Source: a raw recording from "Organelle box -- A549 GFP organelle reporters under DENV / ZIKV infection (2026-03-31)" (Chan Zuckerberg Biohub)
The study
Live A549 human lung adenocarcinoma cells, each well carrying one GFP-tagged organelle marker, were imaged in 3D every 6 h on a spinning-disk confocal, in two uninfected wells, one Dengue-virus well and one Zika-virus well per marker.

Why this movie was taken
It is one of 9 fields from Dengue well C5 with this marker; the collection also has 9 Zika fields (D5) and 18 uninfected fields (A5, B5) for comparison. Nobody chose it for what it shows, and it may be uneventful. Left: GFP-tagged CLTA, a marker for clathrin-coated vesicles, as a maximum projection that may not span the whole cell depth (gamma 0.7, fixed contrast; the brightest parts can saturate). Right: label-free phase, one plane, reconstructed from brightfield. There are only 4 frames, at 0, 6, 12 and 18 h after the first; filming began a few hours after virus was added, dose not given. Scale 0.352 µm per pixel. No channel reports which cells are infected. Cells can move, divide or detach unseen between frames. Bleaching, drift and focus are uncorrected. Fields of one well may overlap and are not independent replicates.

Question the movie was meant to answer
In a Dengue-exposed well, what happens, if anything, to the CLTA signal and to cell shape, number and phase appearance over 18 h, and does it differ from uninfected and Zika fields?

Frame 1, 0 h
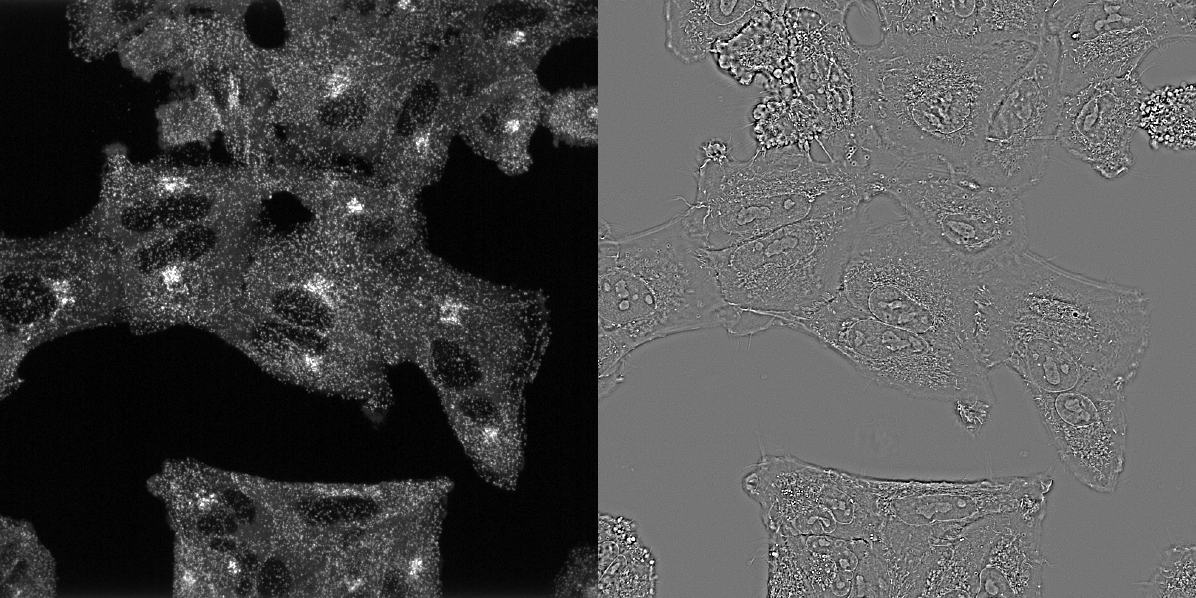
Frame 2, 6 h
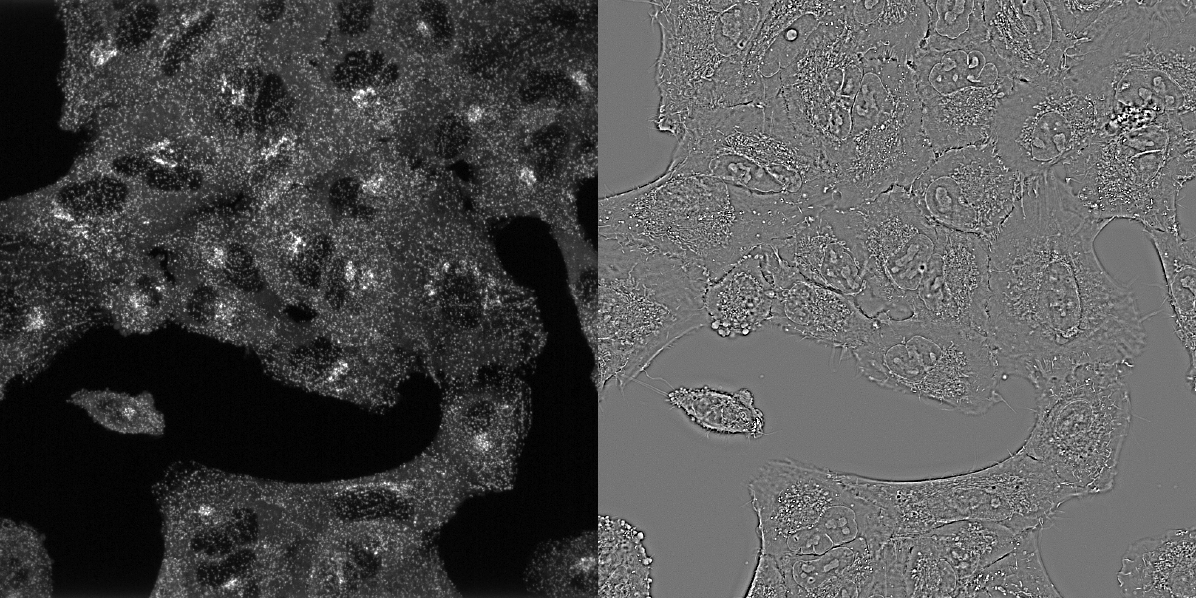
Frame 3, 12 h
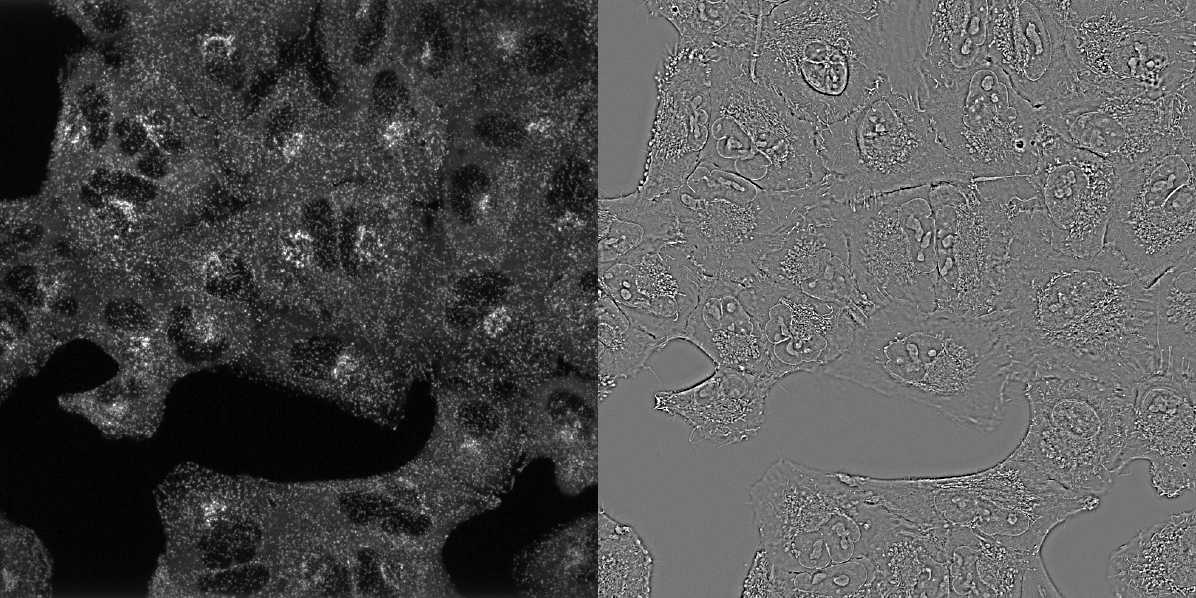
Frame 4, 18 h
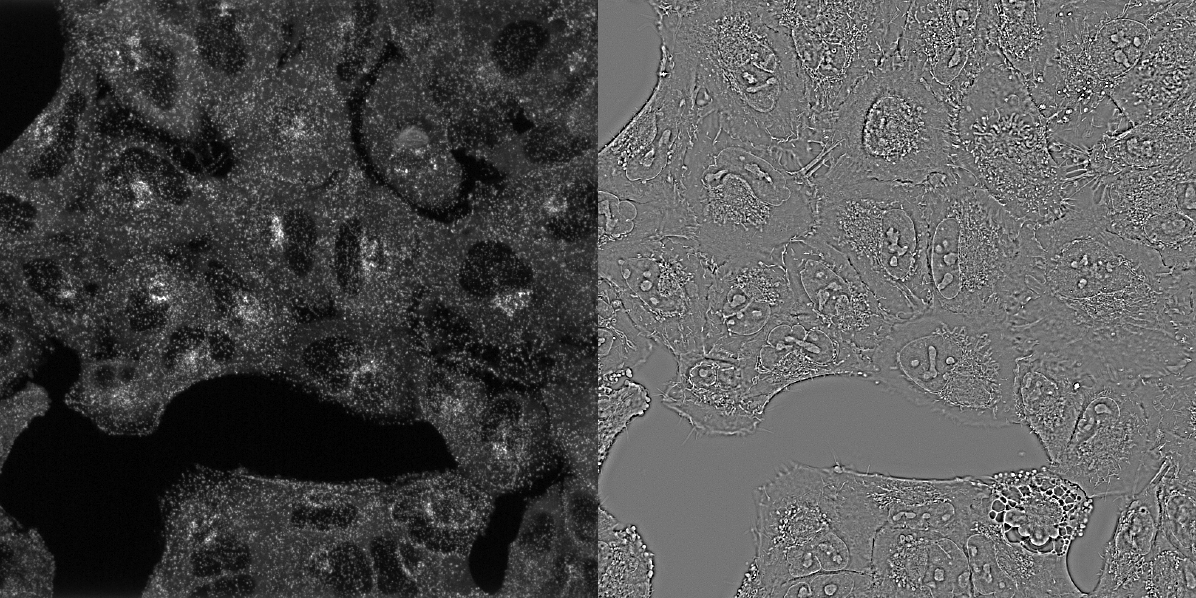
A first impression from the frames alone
One attached, CLTA-positive cell fills with phase-lucent vacuoles within a single 6 h interval. Seen: at 18 h a wreath of large lucent vacuoles surrounds the cell centre where none were visible at 12 h. The cell stays attached and keeps CLTA signal, and neighbours look normal. Known: flavivirus infection, macropinocytosis, failed endolysosomal fission and stress can all vacuolate cells. Inference: the late, all-or-none onset in one cell fits an infected or uniquely stressed cell in a mostly unaffected sheet. It also sits at the mechanically loaded corner of the island, so strain is another option. No comparable cell was noted in the five comparison fields, but one cell cannot show a Dengue effect.

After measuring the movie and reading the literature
One attached cell suddenly fills with vacuoles
In one field of a Dengue-exposed well, one of roughly 34 lung cells was packed with fluid-looking bubbles at a spot that looked ordinary 6 h earlier, while it stayed attached and kept its clathrin signal; nothing shows whether the virus was the cause.

The observation holds, for one cell in one of six movies. At 18 h a cell at the right corner of the lower island is packed with polygonal compartments with bright walls and dark or neutral lumens. At 12 h the site looks like ordinary flat cytoplasm. Phase texture there doubles in the last interval (SD 29.5 to 60.1), while CLTA signal does not fall. Neighbours stay sharp, background grey is unchanged, and no non-overlapping window of that frame exceeds 47.1 against 60.8.

Could the imaging have made it? A focus or display change would affect the frame, so that is unlikely. But the phase is a single reconstructed plane and the GFP a maximum projection, so depth is lost: fluid trapped between overlapping cells could look similar. The 6 h gap also hides how fast the change was and whether the cell arrived from elsewhere.

Are these vacuoles? Edge beads, probably blebs, are bright-filled in the same plane, whereas the compartments are dark or neutral. Local GFP follows the phase walls, peaking at zero shift (r = 0.166). That test weakened on rechecking: r is 0.105 without GFP-dark areas, the upper half alone does not peak at zero, and 1.5% of 711 other windows do as well. It supports, but does not prove, that the network belongs to the CLTA-positive cell. The retained discrete puncta and perinuclear cluster, unlike the diffuse GFP of a dying cell in DENV_0, argue against a dead cell on top. A GFP-dark crescent may be a displaced nucleus together with large vacuoles (inference). Lineage from the right-hand nucleus at 12 h is inferred too.

No equal was seen by eye in five other movies, two uninfected. About 95 Dengue-field nuclei gave one case and about 99 others none, so a chance event would fall in Dengue fields about half the time. "Late, all-or-none onset" is one snapshot and does not favour infection over sporadic stress. Corner strain is weakly supported.

The record has no paper. Nearest opened is Zika-infected myoblasts; drug-treated A549 cells show similar vacuoles, and Dengue-exposed blood has vacuolated mononuclear cells. New is only this one A549 cell. I commit to real vacuolation of an attached cell (80%), cause untested: sporadic stress 60%, virus-driven 30%. Antigen staining with ER and lysosome markers, raw z-planes, and blind counts over all 36 fields would decide.

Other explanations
Causes and compartments are separate questions, so these do not add to 100%.
1. Virus-driven (ER-derived, paraptosis-like) vacuolation: about 30%. For: virus-exposed well, latest frame, related Zika virus is reported to do this. Against: 1 of about 95 Dengue-field nuclei, no infection channel, 0 of about 21 in the one Zika field, and the opened myoblast study saw strong vacuolation at 48 h. Antigen test not available.
2. Macropinosome or endolysosome swelling (methuosis-like or fission failure), a compartment compatible with either cause: about 50%. For: large, lucent, packed compartments; inducible in A549 by 4 h. Against: no inducer given; no tracer or LAMP1/EEA1 here.
3. Mechanical strain at the corner: about 10%. For: concave margins beside it. Against: similar corners in the other fields lack it (by eye).
4. Separate dead cell on top: about 5%. Against: punctate GFP, unlike the diffuse bright GFP of the dying DENV_0 12 h cell; the beaded edge is the island's own free margin. The GFP-phase registration helps less than first thought.
5. Fluid trapped under or between overlapping cells, or packed blebs: about 13%. Blebs are disfavoured by contrast sign. Trapped fluid cannot be excluded from one phase plane and a maximum projection.
6. Focus or reconstruction artefact: about 2%. Neighbours in the frame are sharp and ordinary.

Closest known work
Nearest opened: PMC7508361. Zika-infected human myoblasts show strong vacuolation with ER membrane development, read as paraptosis, at 48 h. Same: massive vacuolation with a flavivirus. Differs: Zika, myoblasts, EM, infection verified. Left as new: only the sight of it in one A549 cell of a Dengue-exposed well, with infection unproven.
Nearest in cell line: PMC9267113 (opened). Jaspine B gives Lucifer-yellow-filled vacuoles in A549 by 4 h; drug, not virus.
PMC5470047 (Monel 2017, tried in a check, not available; known here only through citing papers): massive vacuolation in Zika-infected HeLa cells, fibroblasts and astrocytes (as described).
PMC9555206 (opened): Zika-induced vacuoles in neural progenitors, reduced by heparin.
PMC8121593 (opened): Dengue exposure of whole blood raises vacuolated mononuclear cells at 24 h from 24% to 83%, linked to TNF-alpha. Same virus; other cell type, and common.
PMC4329815 (opened): review of phase-lucent macropinosome vacuoles and methuosis.
PMC9640912 (opened): live ER reporter in Dengue-infected cells shows ER expansion; the word search found no vacuolation or A549 passage.
PMC5342458 (not opened): general review of cytoplasmic vacuolization with pathogens and drugs.

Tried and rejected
First lumen detector (fixed wall threshold) found 1 lumen in the obvious case; its negatives were discarded. The watershed detector finds the case, but it scored ZIKV_0 12 h higher (904 px against 693), and that and the DENV_0 12 and 18 h hits are, by eye, rounded dead cells or debris: a screen, not a classifier. The local-SD screen flagged ordinary texture everywhere. Smoothed phase SD also fails to separate the cell from a rounded one (21.8 against 21.7). The GFP-phase registration, which I first treated as the strongest test, is only supportive after masking and comparison with 711 windows. Dead overlying cell, global focus change, drift and blebs are disfavoured; virus specificity was not testable.

